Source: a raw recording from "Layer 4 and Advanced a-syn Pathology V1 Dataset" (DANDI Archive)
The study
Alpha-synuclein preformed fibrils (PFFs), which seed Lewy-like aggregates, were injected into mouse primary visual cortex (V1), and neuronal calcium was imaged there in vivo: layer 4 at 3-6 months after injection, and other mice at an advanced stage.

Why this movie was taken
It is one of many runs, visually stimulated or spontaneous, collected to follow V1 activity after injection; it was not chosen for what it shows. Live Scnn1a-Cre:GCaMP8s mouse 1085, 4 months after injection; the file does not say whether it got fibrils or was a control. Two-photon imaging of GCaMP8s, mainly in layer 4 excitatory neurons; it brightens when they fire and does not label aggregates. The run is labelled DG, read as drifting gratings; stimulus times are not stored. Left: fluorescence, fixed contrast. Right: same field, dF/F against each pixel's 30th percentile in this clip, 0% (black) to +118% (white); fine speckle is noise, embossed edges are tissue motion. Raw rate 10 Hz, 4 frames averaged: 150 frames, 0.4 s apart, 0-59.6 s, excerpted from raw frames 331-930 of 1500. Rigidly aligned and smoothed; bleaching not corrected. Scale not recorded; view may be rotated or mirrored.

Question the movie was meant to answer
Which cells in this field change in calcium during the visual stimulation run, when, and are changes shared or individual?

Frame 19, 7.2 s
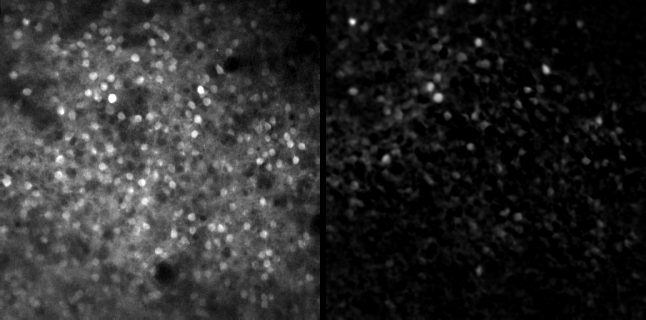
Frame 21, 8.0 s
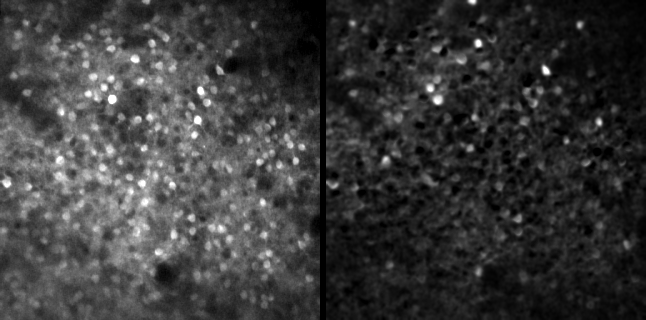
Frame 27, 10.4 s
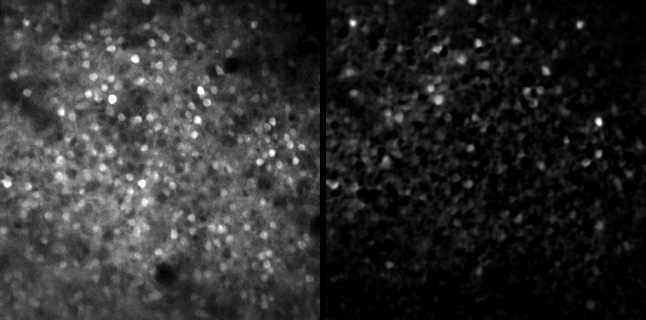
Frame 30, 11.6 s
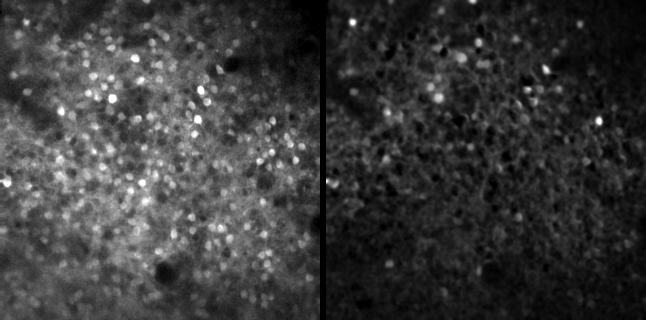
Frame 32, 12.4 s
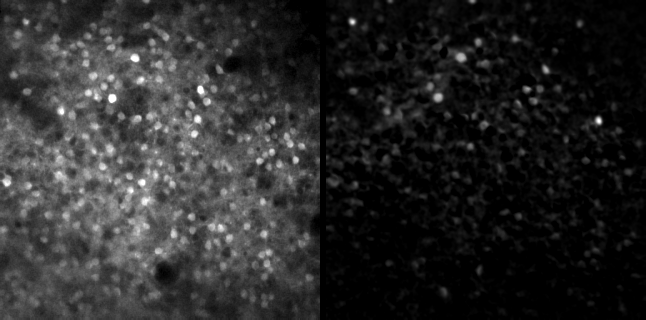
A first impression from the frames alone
One neuron fires on four successive 4 s cycles after a long weak or silent stretch. The contact sheets show this soma bright at about 34.0, 37.2, 42.4 and 45.6 s, weak at 49.2 s and bright again at 53.6 s. The 45.6 s event is not in my notes and fills the gap in a run of events at about 33.6, 37.6, 41.6 and 45.6 s. It also fired at 1.6 and 5.6 s, and is only faint at 25.2 s. If each 4 s cycle were a differently oriented grating, a sharply tuned layer 4 cell should not fire on four cycles in a row. The cell may therefore answer a feature common to all trials (onset, offset, blank or luminance change), or one orientation may be held for several cycles. The waxing and waning over tens of seconds could be state-dependent gain or axial drift of the soma.

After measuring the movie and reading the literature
One neuron answers nearly every 4-second stimulus cycle
One visual cortex neuron brightens once in 14 of 15 successive 4-second cycles of a run labelled drifting gratings, strongly in some and weakly in others, so its apparent silent period is mostly a row of small responses, as a broadly tuned layer 4 cell could give.

The decisive test cannot be run: no stimulus log is stored, so whether this cell follows the grating, which orientation it saw, and whether it answers onset or offset are untested.

What is seen is one cell, and it is more regular than reported. A registered, neuropil-corrected trace shows events in 14 of 15 cycles, with onsets on a 4.003 s period. Twelve of the 14 pass a stricter peak test. Difference images put a soma-shaped flash on the same cell at each event, and none at the last cycle. A control showed this image test to be loose, so the two faintest events, at 17.6 and 22.0 s, are probable rather than certain; but the cell's own off-phase is nearly empty while its phase is full. The silent stretch is therefore mostly small responses, 16-40% of the largest, which is itself clipped by the display. The soma stayed in focus.

The clock belongs to the recording condition. In this movie 99 of 290 cells lock to 4 s, this one most strongly. The population rhythm recurs in two of three other grating runs and in neither spontaneous run. Cells answering at least 65% of 4 s cycles number 2/290, 1/209, 1/255 and 0/288 in the four grating movies and 0/229 and 0/325 in the spontaneous ones; none passes at five other periods. Against this, rec_16239292 has its one cell but no population rhythm, and the looser test does not separate it from chance. That the clock is the stimulus is an inference.

No special explanation is needed. In layer 4 about 90% of cells respond to gratings, selectivity is modest, and the average response to the worst orientation is 24% of peak (PMC7092962). A cell on such a pedestal would answer most directions weakly and some strongly. Trial-to-trial gain changes are also known (PMC4534383). The surprise came from assuming sharp tuning and from small events being faint on contact sheets.

The slow rise and fall of response size stays unexplained. Successive cycles are similar (r=0.39, p=0.03), which random order would not predict. An ordered sequence is not supported consistently, but the test has low power. Shared gain is inconclusive: 41 same-phase cells give r=0.38, p=0.08, and motion and field brightness do not follow it.

Could processing have made it? Averaging four frames cannot alias a faster rhythm at this size. The fixed contrast clips the top events, and the excerpt shows 60 of 150 s, so longer structure is hidden. The cell could not be followed into other runs, treatment is unknown, and no source paper was found. The result is ordinary.

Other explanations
1. Ordered direction sequence giving a slow tuning envelope. About 15-20% as cause of the waxing and waning. For: amplitude smoothness. Against: no lag-8 similarity in main (p=0.51). Lag 8 (p=0.008) and lag 11 (p=0.001) in rec_16238773 and lag 11 (p=0.047) in main are uncorrected over 12 lags. Power for an 8-cycle sweep is 0.23-0.67, less for 12, so not excluded.
2. Same orientation held for several cycles. About 10%. For: lag-1 population similarity in main (p=0.001) and rec_16239338 (p<0.001). Against: absent in rec_16238773 (p=0.79); slow drift gives the same effect; it cannot explain 14 cycles unless one stimulus fills the clip.
3. State gain shared by the population. About 20% as contributor. Mean envelope of the other 41 same-phase locked cells correlates r=0.38 with the target, p=0.08: inconclusive. Per-cycle motion (r=0.15, p=0.58) and detrended field brightness (r=0.22, p=0.42) do not follow it. Median envelope correlation with all locked cells is 0.14. No running or pupil data.
4. Axial drift of the soma. Under 5%: baseline kept.
5. Neuropil or light leak. Under 3%: difference images are soma-shaped.
6. Frame averaging aliasing a faster rhythm (2.25 or 2.75 Hz) to 0.25 Hz. Under 2%: the 0.4 s average cuts these to 9-11% and events rise fast and decay over about 1.5-2 s.
7. Intrinsic 4 s bursting. Under 3%: a third of the field shares the clock.
8. Fibril-induced loss of selectivity. Cannot be tested; injection not stated.

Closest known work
- Nearest: PMC7092962 (opened by passages), two-photon imaging of mouse V1 by depth. Same: layer 4 cells answer gratings very commonly (about 90%), with modest selectivity (OSI 0.32) and a pedestal of 24% of peak. Differs: averages with known stimuli; no trial sequence of one cell; no fibril study. What is left as new is only one cell's unexplained slow envelope.
- PMC4534383 (opened): V1 trial-to-trial gain, shared, multiplicative and additive, including quietly awake mice viewing drifting gratings. Differs: electrophysiology; sharing is inconclusive here.
- PMC9981605 (opened): random versus rotating grating sequences in mouse V1; an ordered sequence shapes response time courses. Differs: known, fast sequence.
- PMC6971207 (opened): layer 4 Scnn1a calcium imaging; within-session adaptation to a repeated phase-reversing grating. Differs: steady decline.
- PMC8397750 (opened): V1 gain variability to movies within and across weeks.
- PMC9329297 (opened): typical adult V1 neuron responds strongly to few gratings, the expectation behind the first reader's surprise.
- PMC8643497 (opened for passages): alpha-synuclein seeding from striatum and cortical imaging; only reference-list passages came back.

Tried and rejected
- Focus loss as cause of the weak stretch: rejected from between-event brightness.
- Phase-picking as the source of periodicity: no cell passes at five other periods with the two-flank test. The looser image test gives false positives at every period, so I do not rely on it for field counts.
- Aliasing by frame averaging: rejected.
- Trial order from population similarity: inconsistent across movies, with mostly low power; no conclusion.
- Motion, field brightness or same-phase cells as the source of the envelope: none significant over 15 cycles.
- Same neuron in other runs: fields did not register.
- Source paper and protocol searches: nothing.

